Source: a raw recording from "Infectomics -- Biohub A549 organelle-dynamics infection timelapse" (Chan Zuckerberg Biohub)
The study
Live A549 human lung adenocarcinoma cells carrying fluorescent reporters are imaged in 3D over time on Mantis, a combined label-free and light-sheet fluorescence microscope. With this marker, 45 fields in five wells received Zika virus (MOI 5) and 9 fields in one well are uninfected controls.

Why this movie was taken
It is one field of a systematic collection on organelle dynamics during infection, not chosen for its content, so it may be uneventful. This field is from Zika well B2. Left: fluorescence, green = SEC61B (endoplasmic reticulum), magenta = pAL17 (viral infection reporter). From general knowledge, not the record, sensors of this kind are anchored in the ER and move into the nucleus once cut by the viral protease. Right: label-free phase of the same field, one plane. 57 frames, 30 min apart, 5 to 33 h after infection (archive's hours taken as the first frame); 9 empty frames are black. 0.260 µm per pixel. Fluorescence is a projection that may miss part of the cell depth, at gamma 0.7 and fixed contrast; bright parts can saturate. No bleaching, drift or focus correction.

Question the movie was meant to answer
Do the ER, the reporter's distribution and cell shape change after Zika virus is added, and if so when and in which cells?

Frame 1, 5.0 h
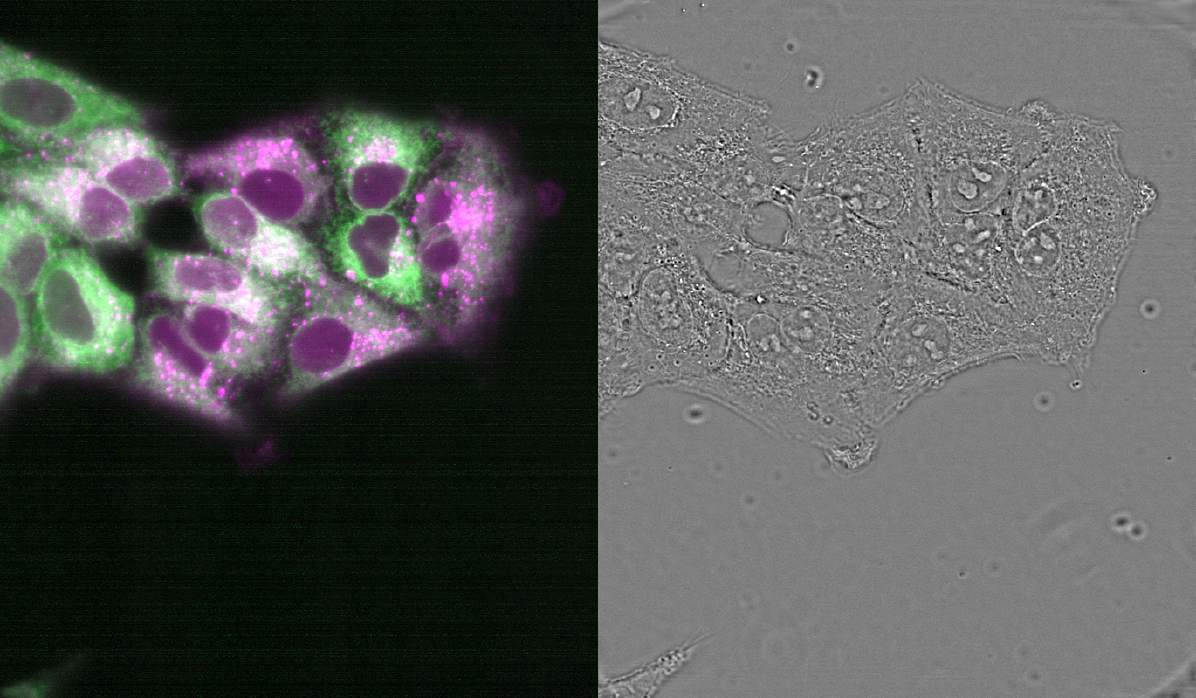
These A549 cells form an epithelial island whose ER may be about to become a virus factory. SEC61B belongs to the translocon, the channel through which ribosomes feed new proteins into the ER, so it marks the nuclear envelope and the network spreading from it. From other work, Zika enters by endocytosis and its RNA is translated at the ER into one polyprotein. The viral NS2B-NS3 protease helps cut this up, and the virus remodels ER membrane into replication sites. If pAL17 is the usual ER-anchored sensor, protease activity should release its fluorescent part into the nucleus.

At 5 h the cells look healthy: they are spread and in contact, with distinct nucleoli and ruffling margins at the island's free edge. The ER is a continuous perinuclear network with clear nuclear rims, though SEC61B level varies widely between neighbours, probably through uneven expression. pAL17 lies mainly in the cytoplasm, partly overlapping the ER and partly in bright puncta, perhaps lysosomes or aggregates. Nuclei are mostly dimmer than the surrounding cytoplasm, so there is no clear sign of protease cleavage. Their faint, variable signal could be leak or overlying cytoplasm in the projection, and it sets each cell's baseline. Which cells are infected cannot yet be told.

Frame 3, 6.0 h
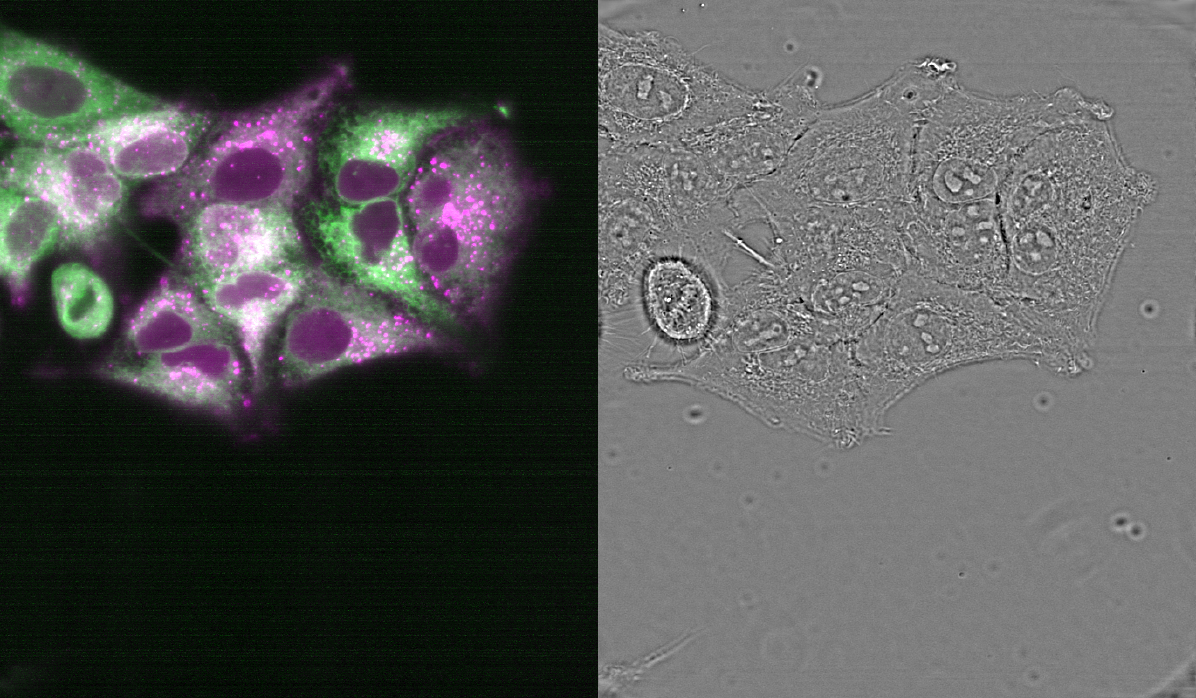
One SEC61B-bright cell beside the gap in the island has entered mitosis. It was still spread with an intact oval nucleus at 5.5 h, and by 6.0 h it is rounded and refractile, held to its surroundings by fine retraction fibres. Its nuclear rim is gone and its ER is gathered into a thick peripheral shell around a dark central bar, probably a metaphase plate and spindle that exclude ER membrane. Rounding could also mean a dying cell, but its smooth outline and ordered ER favour division, which the next frames should settle. With no nuclear envelope, pAL17 cannot be read as nuclear or cytoplasmic here.

The neighbours remain motile: one pushes a pAL17-bearing protrusion out from the free edge, and a thin SEC61B-positive thread spans the gap, perhaps a membrane tether. Elsewhere pAL17 shows no clear nuclear gain and the ER network stays continuous, so there is still no visible sign of protease activity.

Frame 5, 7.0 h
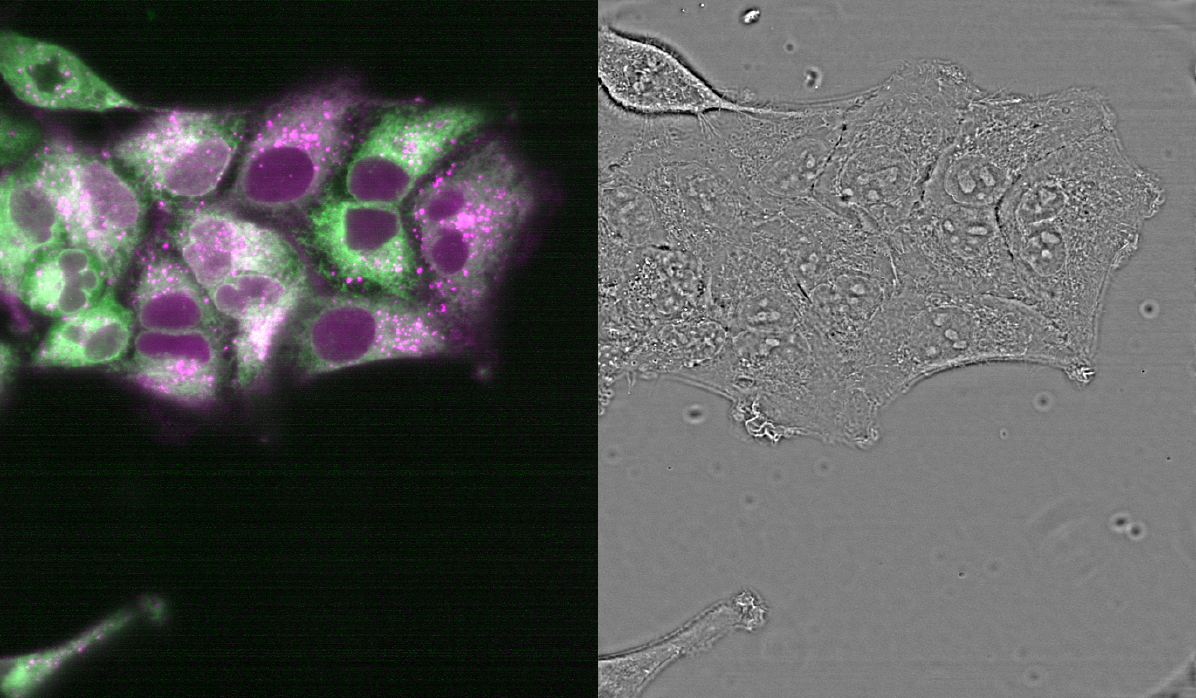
The rounded cell was indeed dividing, not dying: by 6.5 h it has split into two compact, SEC61B-bright daughters, and by 7.0 h both have flattened back into the island. Their ER has rewrapped the chromatin, giving each a nuclear rim again. One nucleus is oval, while the other is split into several rimmed lobes, probably because membrane enclosed unevenly decondensing chromosomes, although missegregation is possible. As the daughters spread and neighbours advance, the gap in the island closes.

A second SEC61B-bright cell, at the island's upper edge, now seems to be entering mitosis. Still spread at 6.5 h with an oval nucleus, it has contracted into a refractile spindle tethered by a thin tail. A ragged dark ring replaces its smooth nucleus, suggesting prometaphase chromosomes excluding ER.

pAL17 shows no convincing nuclear gain, including in the reformed nuclei, so protease activity remains undetected. The cells are still cycling and migrating; whether these dividing cells are infected is unknown.

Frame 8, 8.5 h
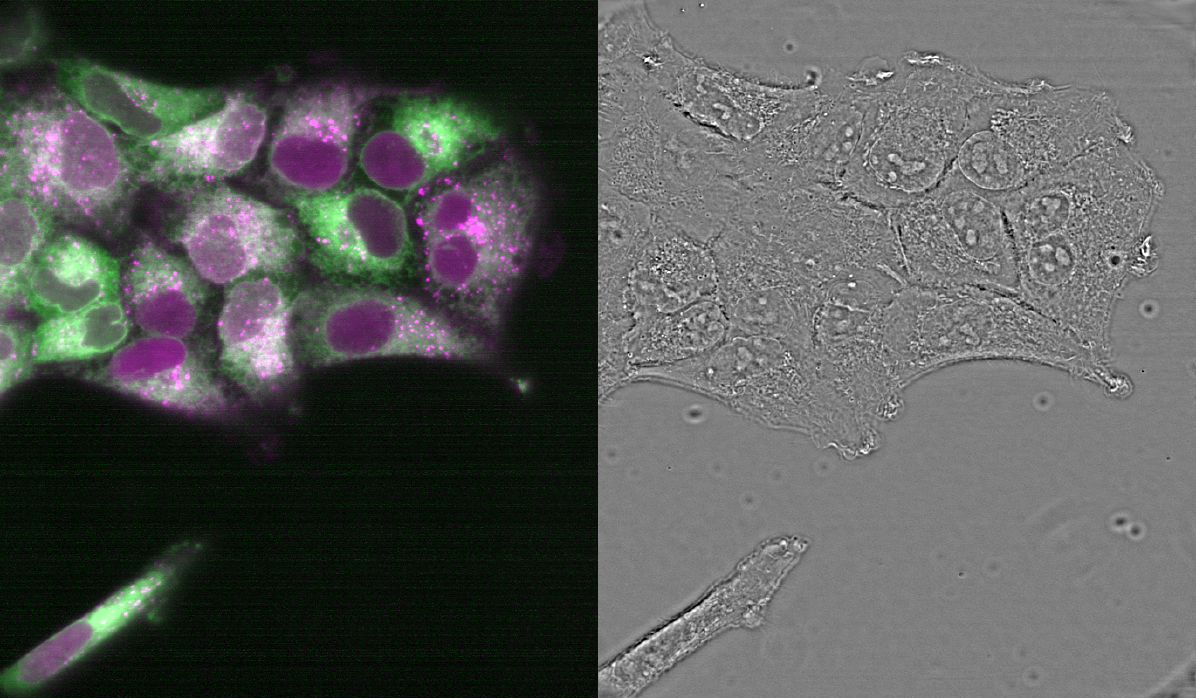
The upper-edge cell completes its division: the ragged ring at 7.0 h was indeed prometaphase. Two SEC61B-bright daughters lie side by side by 7.5 h, and by 8.0 h the ER has rebuilt a clear nuclear rim in each. One daughter then flattens along the island's edge with an elongated nucleus. In the earlier division, the lobed nucleus has become one crescent by 8.0 h, which favours uneven envelope reassembly over missegregation, while its sister's nucleus has become notched.

Nuclear shape is also plastic in non-dividing cells: a bilobed central nucleus smooths into an oval, and another folds and partly relaxes. Crowding and cytoskeletal pulling probably cause this. A lone spindle-shaped cell crawls toward the island, its nucleus trailing.

pAL17 has risen by roughly 30% since 7.0 h in one SEC61B-poor nucleus at the island's lower edge, and by roughly 20% in an upper-edge nucleus and one nucleus of the tip cell, while the neighbouring lower-edge nucleus and others stay flat or fall. Focus or nuclear rounding could explain such small gains, so they only hint at protease cleavage. The newly divided nuclei remain low.

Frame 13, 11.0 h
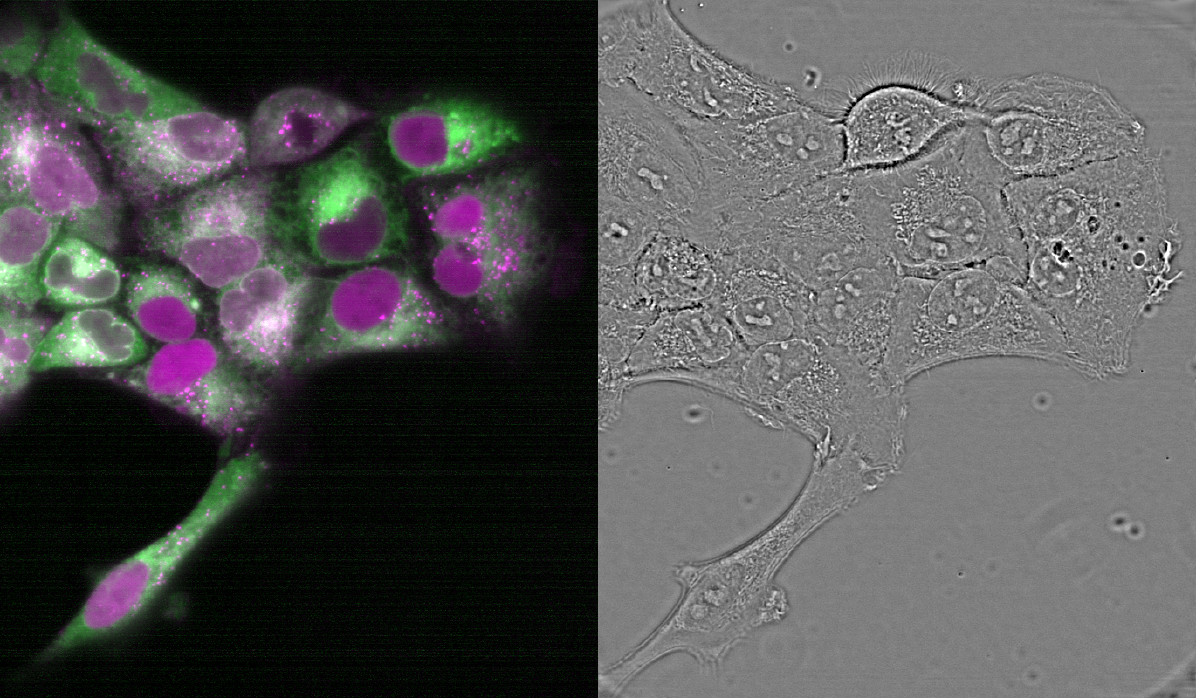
The Zika protease is now probably active in a subset of cells. pAL17 climbs steadily through 11.0 h in several nuclei, including two touching cells at the island's lower edge, the paired nuclei of the tip cell and a SEC61B-bright cell beside it; the brightest lower-edge and tip nuclei have nearly doubled since 8.5 h. A similar ER-anchored sensor begins to reach nuclei about 8 h after dengue infection (PMC9640912). This strengthens the hint noted at 8.5 h: a sustained rise beside nuclei that stay low is hard to blame on focus, and it runs against a general dimming. Cytoplasmic pAL17 fades in some of these cells, but uninfected cells fade over the same hours too, so fading alone does not show cleavage. The daughters of the first division remain low, so they are uninfected, later in infection or poor in reporter.

One reporter-positive cell at the upper edge rounds up between 10.5 and 11.0 h, with dense retraction fibres. Its nuclear pAL17 spreads through the cell around a dark centre, probably chromosomes after envelope breakdown; early death is less likely.

A central SEC61B-bright cell gathers its ER into a mass that indents its nucleus. Zika does this in other work, but its pAL17 barely rises. Dark, round bodies appear in the tip cell by 9.5 h, perhaps vacuoles or lipid droplets. The lone crawling cell reaches the island.

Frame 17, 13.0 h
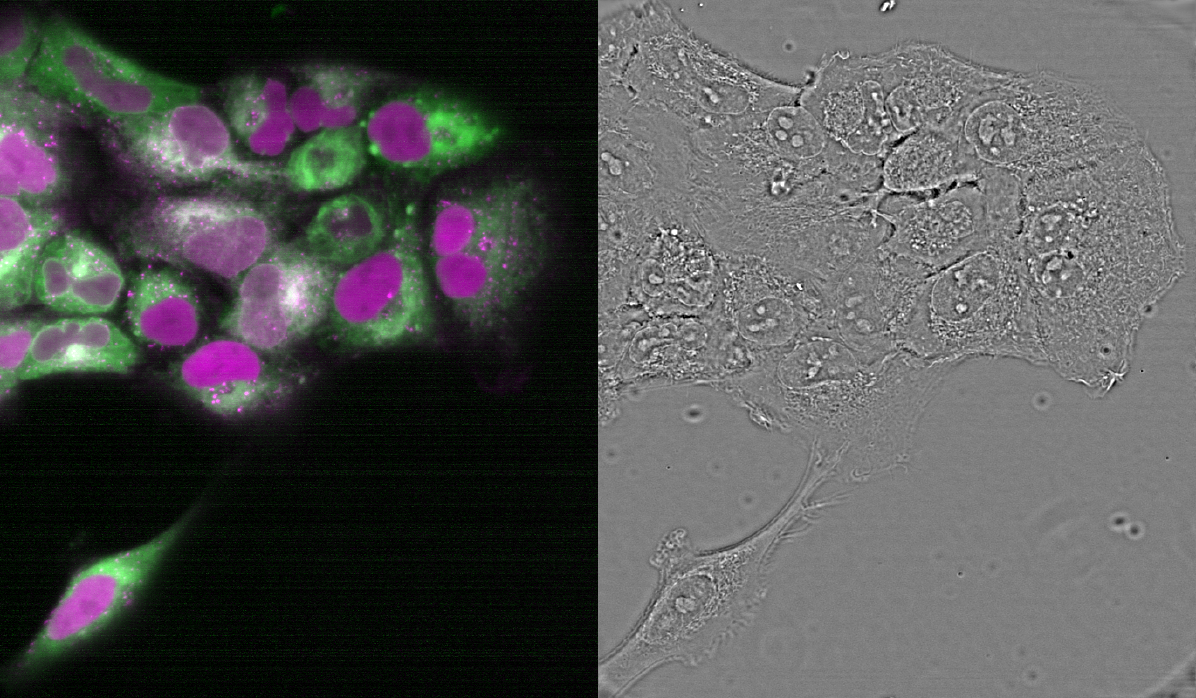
Infected-looking cells can still divide, and the freed reporter returns to the rebuilt nuclei. The reporter-positive cell that rounded up at 11.0 h was in mitosis: two daughters appear by 11.5 h, and pAL17 refills both nuclei by 12.0 h. This rapid return fits a cleaved, soluble reporter being re-imported once the nuclear envelope reseals. Both nuclei then become lobed, as in the first division.

The central SEC61B-bright cell also divides. Its ER mass persists to 12.0 h, opens into curved sheets around a dark chromosome region as the cell rounds at 12.5 h, and is shared between two daughters by 13.0 h. The mass I linked to Zika at 11.0 h may therefore have been ordinary juxtanuclear ER, though early infection is not excluded; nuclear pAL17 stays low in the daughters.

Protease activity probably spreads: nuclear pAL17 rises in cells at the island's inner side and in the crawling cell, whose ER draws back from the island while a thin process stays attached. The first division's daughters and two central cells still retain cytoplasmic reporter, so infection remains asynchronous.

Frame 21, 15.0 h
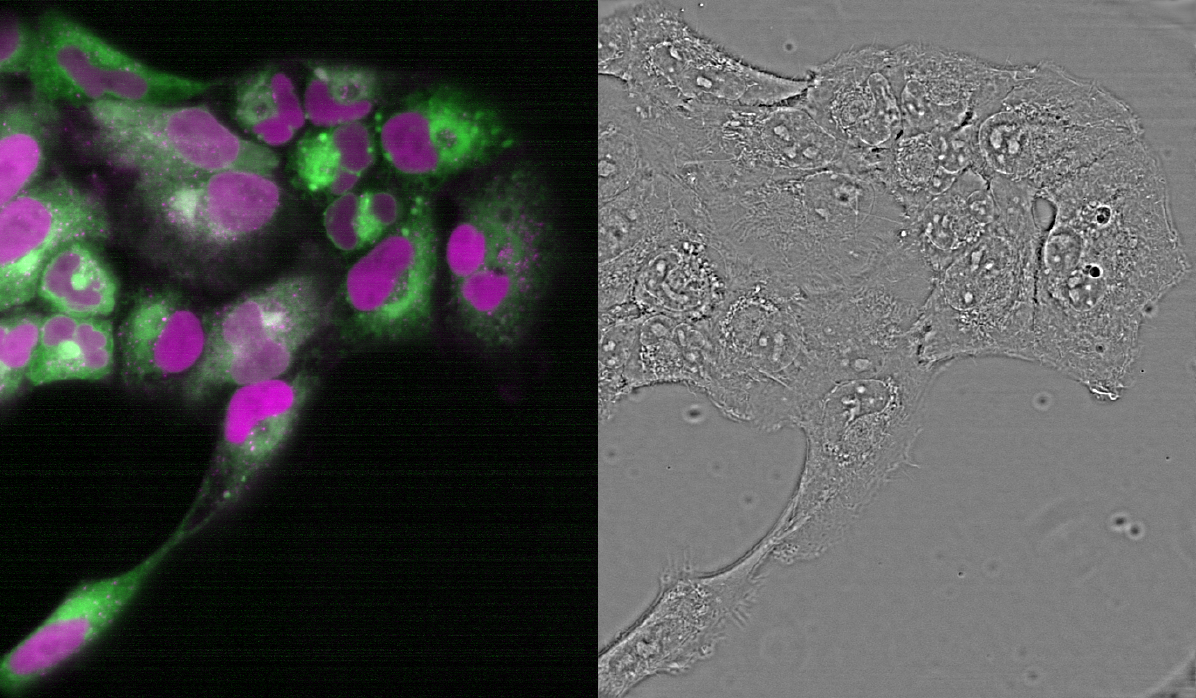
The cells are gathering their ER into compact juxtanuclear masses beside bent nuclei, consistent with Zika building replication membranes. In other work Zika draws the ER into dense perinuclear replication compartments (PMC10754076), and in A549 cells its replication vesicles cluster on one side of the nucleus (PMC13288479). At the island's lower edge, the strongly reporter-positive nucleus bends from an oval at 13.0 h into a kidney shape around SEC61B-rich cytoplasm. In a central cell, a diffuse perinuclear crescent tightens into one dense spot, while cytoplasmic pAL17 fades relative to the nucleus, suggesting that protease activity has reached it too.

The first division's daughters form similar masses, and their nuclei stay folded around them more than eight hours after mitosis, so slow reshaping after division is not the whole story. The newest daughters have nuclear rims by 13.5 h, each nucleus already in two unequal lobes, then pack ER beside them. Uninfected cells in this experiment also carry lobed and cleft nuclei, but they keep their ER spread as a network. The dense ER mass is therefore the better sign of viral remodelling; pressure from it is only one possible cause of the lobing.

The tip cell keeps its dark, round bodies and separates locally from its neighbour. The lower-edge cell stretches toward the still-tethered lone cell.

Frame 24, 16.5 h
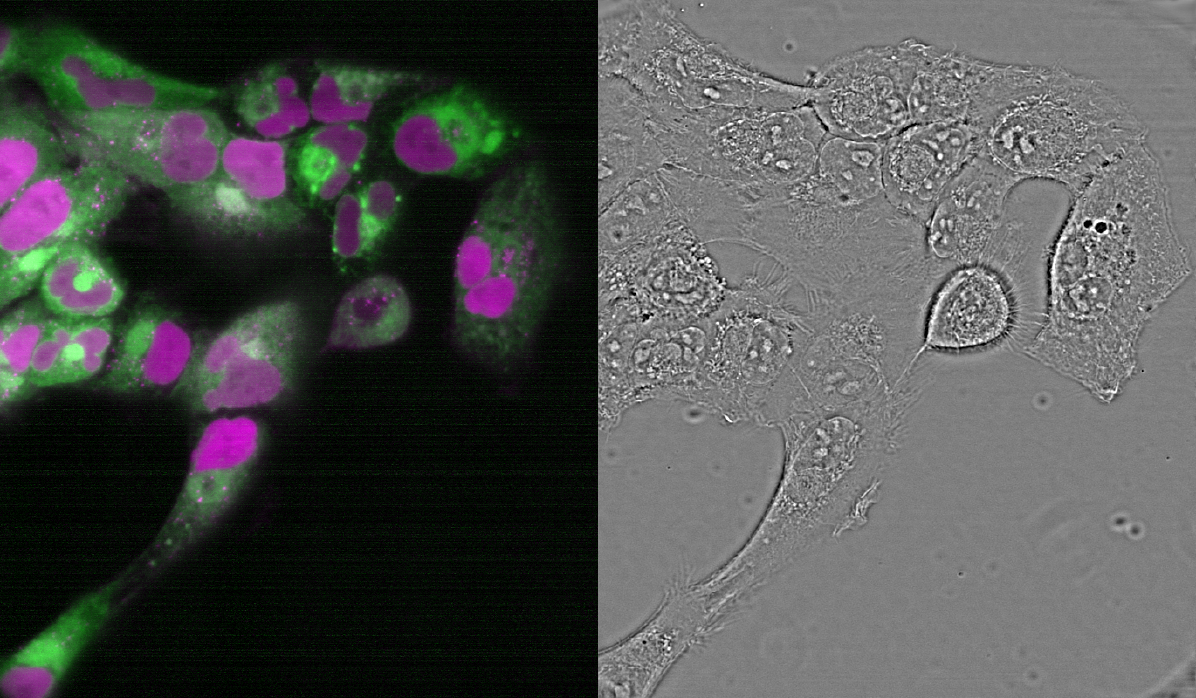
A second reporter-positive cell, between the island's centre and its tip, is probably entering mitosis, so protease activity has still not blocked the cell cycle. It is spread with an oval, pAL17-filled nucleus at 15.5 h. By 16.0 h it has pulled in from its neighbours and its pAL17 has left the nucleus and spread through the cell around a ragged dark centre, as expected when envelope breakdown releases a soluble reporter and chromosomes exclude it. By 16.5 h it is round, with dense retraction fibres and a tail. Early death is possible, but the earlier rounded cells all divided. Its contraction widens the gap beside the tip cell.

Elsewhere, the juxtanuclear ER masses persist, and a central nucleus folds more deeply around its mass. The lower of the two upper central nuclei, beside a compact ER mass, becomes about a third brighter in pAL17 since 15.0 h while its area shrinks by about a fifth. Its total pAL17 barely changes, so compaction is concentrating reporter already inside rather than new cleavage adding more. The lone cell crawls away, still tethered.

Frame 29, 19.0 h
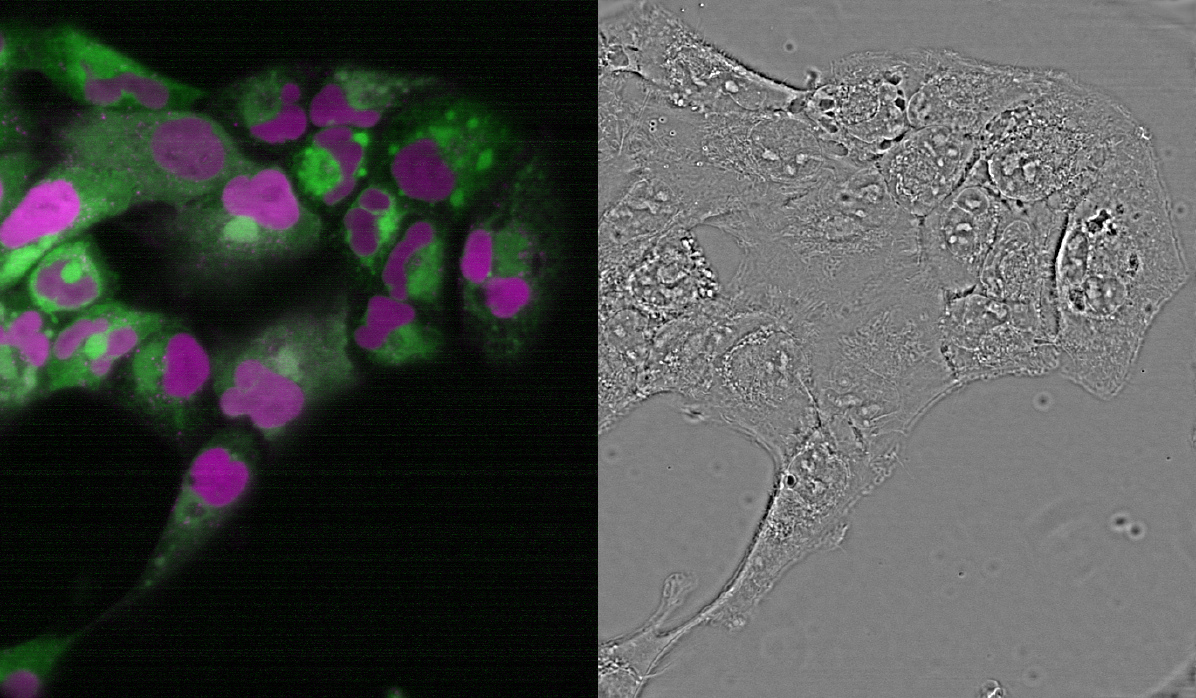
The second reporter-positive cell completes its division, so active protease has still not blocked mitosis. Two flattened daughters are present by 17.0 h, pAL17 only partly restored to their nuclei; by 17.5 h both nuclei are filled, consistent with re-import of a soluble, already cleaved reporter. SEC61B-rich masses then sit beside the nuclei, which change from ovals to lobed or curved shapes by 18.5 to 19.0 h. This fits ER packing shaping the nuclei, but lobed nuclei also occur in uninfected cells of this experiment, so division itself may contribute. The spreading daughters gradually close the gap beside the tip cell.

ER remodelling differs between cells: in the SEC61B-bright cell near the tip, the ER ring beside the nucleus disperses while globules already present at its edge multiply and enlarge, while central cells keep single compact masses. In other work, Zika's ER clusters first form at several sites and later merge beside the nucleus (PMC10754076), so this cell may be at a different stage; swollen cisternae are also possible. Cytoplasmic pAL17 puncta become sparser in several cells, perhaps through cleavage or turnover, but uninfected cells dim and lose puncta too. Dark bodies persist in the tip cell and appear in the upper-edge and lower-edge cells, possibly vacuoles or lipid droplets, but no cell visibly dies.

